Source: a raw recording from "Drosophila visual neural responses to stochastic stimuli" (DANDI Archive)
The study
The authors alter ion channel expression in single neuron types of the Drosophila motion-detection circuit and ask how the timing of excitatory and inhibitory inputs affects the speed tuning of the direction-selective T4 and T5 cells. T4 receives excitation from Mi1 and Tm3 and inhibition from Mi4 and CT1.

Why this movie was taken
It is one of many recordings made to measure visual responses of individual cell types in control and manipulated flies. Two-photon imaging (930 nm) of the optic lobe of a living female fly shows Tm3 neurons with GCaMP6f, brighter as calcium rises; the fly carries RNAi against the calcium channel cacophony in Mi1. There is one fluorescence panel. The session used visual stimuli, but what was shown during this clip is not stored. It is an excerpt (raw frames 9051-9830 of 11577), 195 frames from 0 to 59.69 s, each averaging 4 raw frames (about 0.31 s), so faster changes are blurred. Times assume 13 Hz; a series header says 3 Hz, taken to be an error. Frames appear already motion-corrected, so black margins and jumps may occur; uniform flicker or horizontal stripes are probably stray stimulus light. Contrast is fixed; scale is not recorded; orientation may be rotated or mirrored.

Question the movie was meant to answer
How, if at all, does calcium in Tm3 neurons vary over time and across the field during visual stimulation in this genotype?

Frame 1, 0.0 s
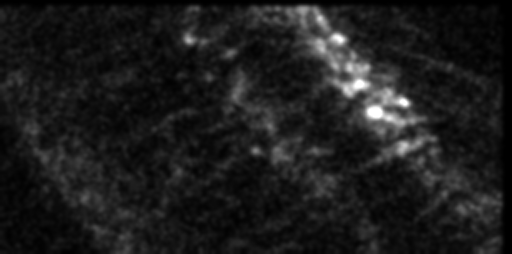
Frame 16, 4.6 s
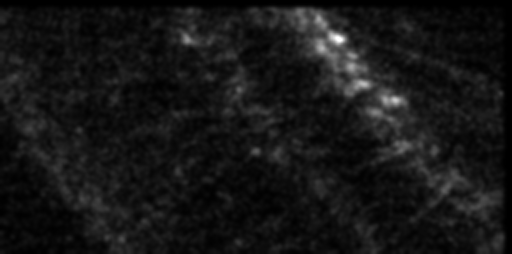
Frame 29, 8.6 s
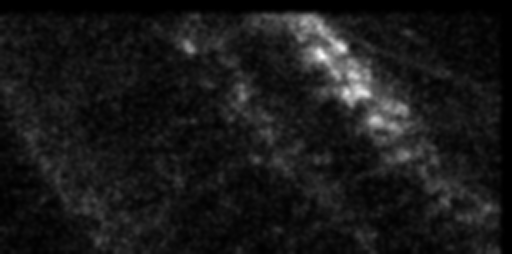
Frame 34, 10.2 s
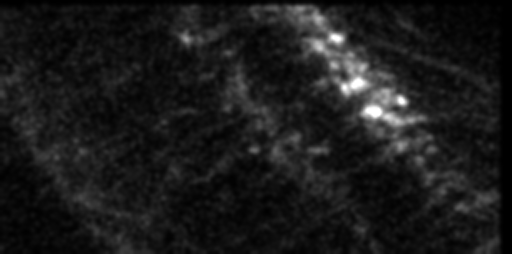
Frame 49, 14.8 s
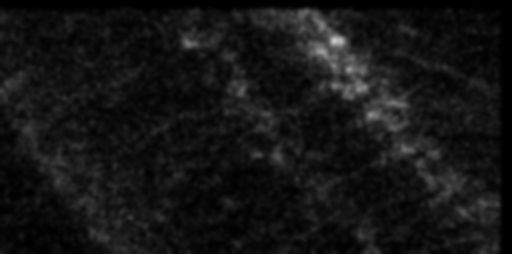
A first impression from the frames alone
Two neighbouring Tm3 arbor groups alternate in roughly 5 s turns. Frames: the edge pair leads at 0-3.4, 10.2-12, 21.5, 29.8-34.5, 40-44 and about 52 s. The upper inner varicosity leads at about 8, 15-19, 25, 36-39, 46-50 and 59 s. The earlier summary gives near-zero frame-by-frame correlation and a cycle of about 10 s. Sharp frames (25.5 and 46.8 s against 3.4, 32.3 and 42.5 s) show the same varicosities with exchanged brightness, which argues against a pure focus change. Knowledge: medulla columns map visual space and Tm3 prefers light increments, so a common full-field flash would be expected to drive both groups together. Inference: either the stimulus reaches the two places at different times, or one group is released from surround inhibition or rebounds while the other is driven. An opposed-phase push-pull within one cell type would be worth knowing about, especially with Mi1 output probably reduced.

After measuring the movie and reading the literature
Fly visual neurons switch on a 5-second clock
In one fly, two neighbouring patches of visual neurons take turns being bright every five seconds; five other flies share the ten-second rhythm, though not the two large opposed patches, so the turns most likely come from what was shown to two parts of the fly's view, which could not be checked.

Two limits first. The stimulus record is missing, so cause cannot be tested; and the two large opposed territories occur in 1 of 6 movies, so nothing here generalises to Tm3 or to the RNAi genotype.

Within that movie the alternation is real. The upper varicosity is brighter in its own 6 half-cycles (0.35-0.66 dF/F) than in the other 6 (0.00-0.15), and the mid-band pair the reverse (0.25-0.81 against 0.02-0.21), without overlap. The difference has one main period, 10.0 s, and exceeds every one of 500 autocorrelated surrogates with free phase and period. The first reader's near-zero frame correlation (-0.13) arises because shared fast fluctuations sit on top of the slow exchange.

Focus or movement is unlikely to be the main cause: they explain 8.5% of the difference against 65% for a square wave, and the effect holds in still, sharp and blurry frames. Some measurements go the other way. Patterns in other tissue predict the phase, mean vertical shift differs by 1.1 px, and dark gaps beside the band follow their neighbours. Averaging four frames cannot create the cycle; a single plane and 60 s excerpt limit the test.

The reader's two groups are parts of two adjoining territories. Preference reverses over about 72-100 px along the band, the difference image is one-signed on each side, and an intermediate varicosity is active in both halves (0.22 and 0.28). Medulla columns are retinotopic (established knowledge), so the territories probably view different directions (inference).

The clock is shared: clean at 10.0 s in 3 of 5 other flies, weak in one control, unstable in one RNAi fly. Where it is clean, nearly all responsive tissue changes with one sign. An external 5 s schedule is the simplest cause of timing, about 92%.

How opposite sign arises is unresolved. I favour different local drive (about 60%) over surround suppression (about 24%). Inside half-cycles the residual correlation is -0.06 (95% CI -0.25 to 0.16); injecting a coupling of 0.3 would give -0.36, so strong direct push-pull is disfavoured but weak coupling is not. The result depends on removing a far-field signal that may include Tm3; before that it is positive. Half-cycle strengths also do not trade off. No clear rebound decay is seen.

Nearest opened paper: PMC8371135, opposite-sign responses within OFF-pathway cell types. What is left as new is a single, unexplained Tm3 example. The source paper could not be opened.

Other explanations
Surround suppression or disinhibition (one territory driven, the other suppressed then released): about 24%. For: opposite sign under a clock that is one-signed elsewhere. Against: no resting baseline, so suppression cannot be told from lack of drive; no residual negative coupling; half-cycle strengths of U and E do not trade off, they rise together (r 0.65 within U-phases, 0.39 within E-phases, n = 6 each).
Rebound: about 3%; no clear decay over 5 s.
OFF preference, local luminance or receptive fields off the screen: about 8%; not separable without the stimulus.
Stimulus-locked tissue or focus movement: about 4%. For: decoders on other tissue predict D (cross-validated r 0.53 fibres, 0.23 proximal band, 0.90 mid-band), though those places can hold Tm3 signal; dy differs by 1.1 px between phases, mainly from shifts at 26-29 s; two dark gaps beside the band follow the neighbouring territory (r +0.38 and -0.30), as scattered or out-of-focus signal would. Against: still and sharp frames, 8.5% versus 65% of variance, broad territories, and a bright varicosity about 20 px from U with r(D) = 0.09 (partly clipped).
Stray light, bleaching, splicing: about 1%; none gives opposite signs in adjoining tissue.
Mi1 cacophony knockdown as cause: not supported, 0 of 2 other flies of this genotype; not tested with matched stimuli.

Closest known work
Nearest: PMC8371135 (opened by passages). Same: CT1 rises to ON bars around its OFF field and falls inside it, and a few Tm9 cells fall to OFF flashes, which the authors attribute to fields beyond the screen edge; so cells of one type can give opposite signs to one stimulus. Differs: OFF pathway, known stimuli, averaged responses; no Tm3, no 5 s territories.
PMC13211874 (opened by passages): Mi1 receptive fields from ternary noise; C2 proposed to help build inhibitory surrounds. Differs: not Tm3, no opposed territories.
PMC3466426 (opened by passages): blowfly medulla activated retinotopically in succession by moving edges. Differs: tangential structures, faster sequence.
PMC7485980 (opened by passages): nothing on Tm3 found. PMC5435463: abstract only, not opened.
Left as new: only the unexplained example of two adjoining Tm3 territories in opposite 5 s states in one fly.

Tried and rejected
Smoothed-trace circular shift: p 0.06-0.09, weak for periodic signals; replaced by AR1 surrogates with free phase and period. Mann-Whitney on half-cycles (p 0.002) kept only as description, since phase was fitted. Shifted-clock control fails for 2216 (55.6% false consistent pixels) and is high for 2189 (32.3%). The possible push-pull patches in 3337 were dropped as below control. Within-phase flicker as evidence of dynamic drive: rejected, U and E flicker together and the amplitude is roughly proportional to brightness, though relative flicker is not constant. Onset alignment across movies on the session clock: none, and uninformative as stimulus start times are not stored. Stray-light readout failed in a check (plot error) and was redone in a check. Excerpting, averaging 4 raw frames and a single optical plane: averaging blurs onsets and cannot make a 10 s cycle; a single plane leaves focus open; the 60 s excerpt limits the test to six cycles; display clipping flattens peaks.

